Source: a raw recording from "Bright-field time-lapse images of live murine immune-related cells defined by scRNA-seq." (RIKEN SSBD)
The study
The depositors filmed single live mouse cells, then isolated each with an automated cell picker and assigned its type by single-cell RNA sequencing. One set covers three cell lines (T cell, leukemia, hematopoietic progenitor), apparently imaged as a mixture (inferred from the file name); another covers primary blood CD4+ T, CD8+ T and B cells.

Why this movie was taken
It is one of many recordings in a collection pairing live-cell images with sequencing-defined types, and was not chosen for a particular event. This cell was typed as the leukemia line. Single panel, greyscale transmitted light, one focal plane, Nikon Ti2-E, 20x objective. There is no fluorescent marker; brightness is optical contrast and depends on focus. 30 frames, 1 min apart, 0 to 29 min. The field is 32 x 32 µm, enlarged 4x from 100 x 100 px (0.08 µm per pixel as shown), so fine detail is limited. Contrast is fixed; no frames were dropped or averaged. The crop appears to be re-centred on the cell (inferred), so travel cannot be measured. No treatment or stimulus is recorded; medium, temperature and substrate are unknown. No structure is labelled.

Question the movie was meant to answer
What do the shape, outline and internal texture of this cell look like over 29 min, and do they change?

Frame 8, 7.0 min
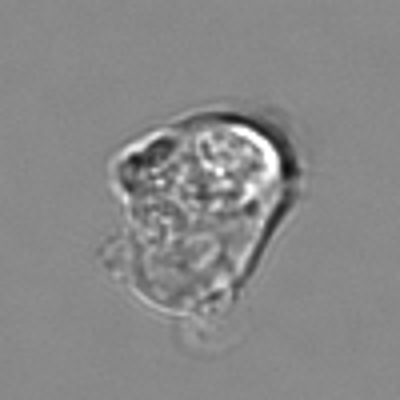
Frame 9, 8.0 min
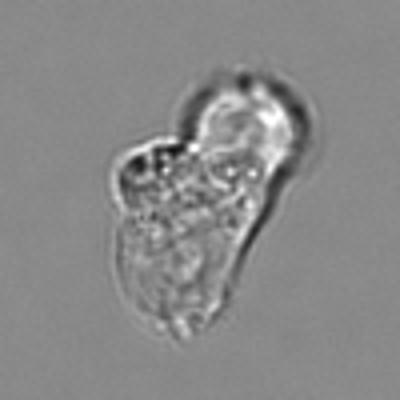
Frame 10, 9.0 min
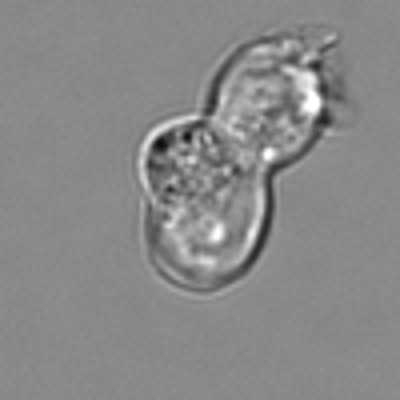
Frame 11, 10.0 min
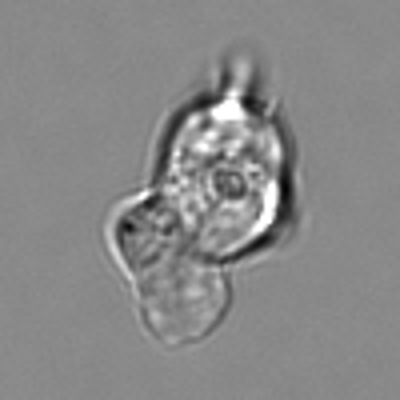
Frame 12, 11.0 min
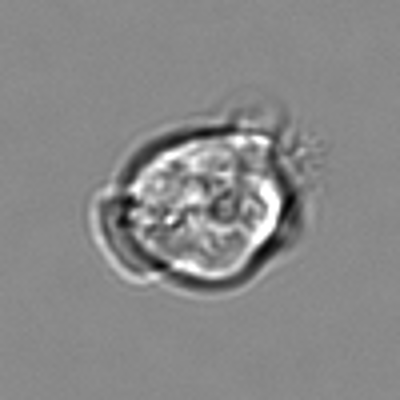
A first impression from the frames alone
A rear bleb becomes the new leading front within about two minutes. Frames: a dome beside the knob rounds into a smooth, almost granule-free lobe at 8 min, with an arc at its base. By 9 min the arc is gone, granules enter and the lobe has a fold, spike and veils. By 10 min it holds most of the cell contents. Established knowledge: blebs normally regain cortex and retract. Inference: this one was apparently stabilized and converted to an actin-driven front, so a pressure failure may set direction, with no stimulus recorded.

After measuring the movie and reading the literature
A smooth rear bulge becomes the new front
In one turn of one crawling mouse leukemia cell, a smooth bulge swelled on the trailing flank, most of the cell's outline shifted into it within about two minutes, and the cell then travelled in that direction; whether the bulge caused the turn is untested.

This is one event in one cell, the only one seen in six movies, and the mechanism proposed for it cannot be tested without an actin or membrane label.

The sequence itself is real. At 8 min a smooth, necked lobe makes up 40% of the cell's outline and is poor in granules (3 dark puncta per 100 µm2; body 10, knob 30). At 9 min it carries a spike and fringe and has 24 per 100 µm2; by 10 min it is 66% of the outline. Projected area hardly changes, so redistribution of contents is likely, although volume was not measured. Focus alone does not explain the empty look, because the lobe is dark-rimmed at 10 min too and full of granules.

Travel turned out to be measurable. The faint background correlates between successive frames at 0.41-0.69, against 0.21-0.26 for unrelated movies, and two-step shifts agree with summed steps to one pixel. With crop motion removed, the cell moved down for 7 min and then turned. The lobe lay 115 degrees or more from the earlier heading. Both leading and trailing edges then advanced toward that side, with setbacks at 11 and 14 min, over about 10 min. So 'rear' and 'new front' are fair terms.

The causal story fared worse. Spikes and a fringe stood at or next to the site at 4-5 min, which the first reader had said would count against the idea. The dome first appeared at 6 min, sank at 7 min and swelled again. Of five smooth lobes scored in this cell, one became the front; the others pointed away from later travel or were withdrawn. The arc at the base cannot be told from granules. At one frame a minute, cortex loss and return are inference.

Two other leukemia cells form smooth lobes, but 0 of 5 other movies gave an established conversion, and tracking in the two motile ones is weak. 

The record says nothing of this event and no paper was found. The nearest known result is in nocodazole-treated T cells, which turn often and move toward a blebbing area with cytoplasmic flow into it (PMC2808253). A bleb that fails to retract sets polarity in zebrafish progenitors (PMC4328143), and reviews cover unretracted leading blebs, blebs at spiky sites and switching of protrusion type. What remains is a clear example in an unlabelled mouse leukemia cell with no recorded treatment. The best account, at about 55%, is ordinary amoeboid turning that mixes blebs and actin protrusions; an actin-driven front with no true bleb is a serious rival at about 30%.

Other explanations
1. Actin-driven front or lobopod at a previously active flank, with no true bleb: about 30%. For: spikes and fringe there at 4-5 min; leading-edge advance of about 2-3 µm/min at this sampling needs no bleb. Against: smooth, granule-poor, necked dome at 8 min; the fringe is absent at 6-8 min.
2. Passive squeezing of contents by contraction of the old front, or rolling/tilting of a poorly attached cell: about 12%. For: the dark rim suggests that the lobe is out of plane; the old front becomes a smooth pale sac at 9-10 min and is gone by 11 min; volume was not measured. Against: net travel toward the lobe side for about 10 min.
3. Focus, crop or splice artefact, or two touching cells: about 3%. Against: background registers continuously through the event, no repeated frames, near-constant area, the same knob throughout, granules on both sides of the neck.

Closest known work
Nearest: PMC2808253 (opened). CCRF-CEM T cells given nocodazole extend sequential blebs in one membrane region, move that way with cytoplasmic flow toward it, turn often and lack a stable uropod. Same: bleb side becomes the travel direction and contents appear to flow in. Differs: drug-treated; here no treatment is recorded and the knob persists. What is left as new is only this example in an unlabelled mouse leukemia cell, with spikes before and after the lobe.
PMC4328143 (opened at search terms): in zebrafish progenitors failed bleb retraction led to stable polarization. Differs: cortical flow imaged, stable bleb; here the front becomes spiky.
PMC9337749 (opened) and PMC3989058 (opened): reviews; leading blebs that do not retract, blebs at spiky sites, Walker cells switching between blebs and lamellipodia.
PMC4749172 (opened): blebbing Walker cells fully reverse direction in 10 min when an electric field is flipped; imposed cue.
PMC4552846 (search abstract only): blebs induced in leukocyte fragments.

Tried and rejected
Lobe census: cosine of lobe direction with displacement over the next 3 min was -1.00 (0 min), -0.34 (2), -0.27 (5), 0.22 (6), 0.86 (8), 0.91 (9), 0.53 (23), -1.00 (24); 6-9 min and 23-24 min are each counted as one lobe. The 23-24 min lobe was withdrawn. The one-minute cosines are partly circular, because a swelling lobe drags the centroid toward itself; the trailing-edge advance is the better test.
Edge-roughness by sector gives 2.7 and 1.9 µm2 in the right-hand sector at 4 and 5 min, 0.3 at 6 min and 2.2 at 7 min: coarse, with a moving centroid, and the 7 min value counts against a clean loss of fringe in that sector.
Arc as residual cortex: not resolvable.
Puncta at 7 min (41 per 100 µm2, 4 spots) and 6 min (0, 0 spots) come from small regions, the former inflated by bright-rim texture; not used, but together they do not show a steady granule-free dome.
Splice, saturation and drift: background steady, no repeated frames, saturated pixels at most 0.4% at 6-12 min.
Projection: one focal plane, so areas are projections and part of the lobe growth may be height change. No averaging was done; the depositors' crop shift was measured and removed.

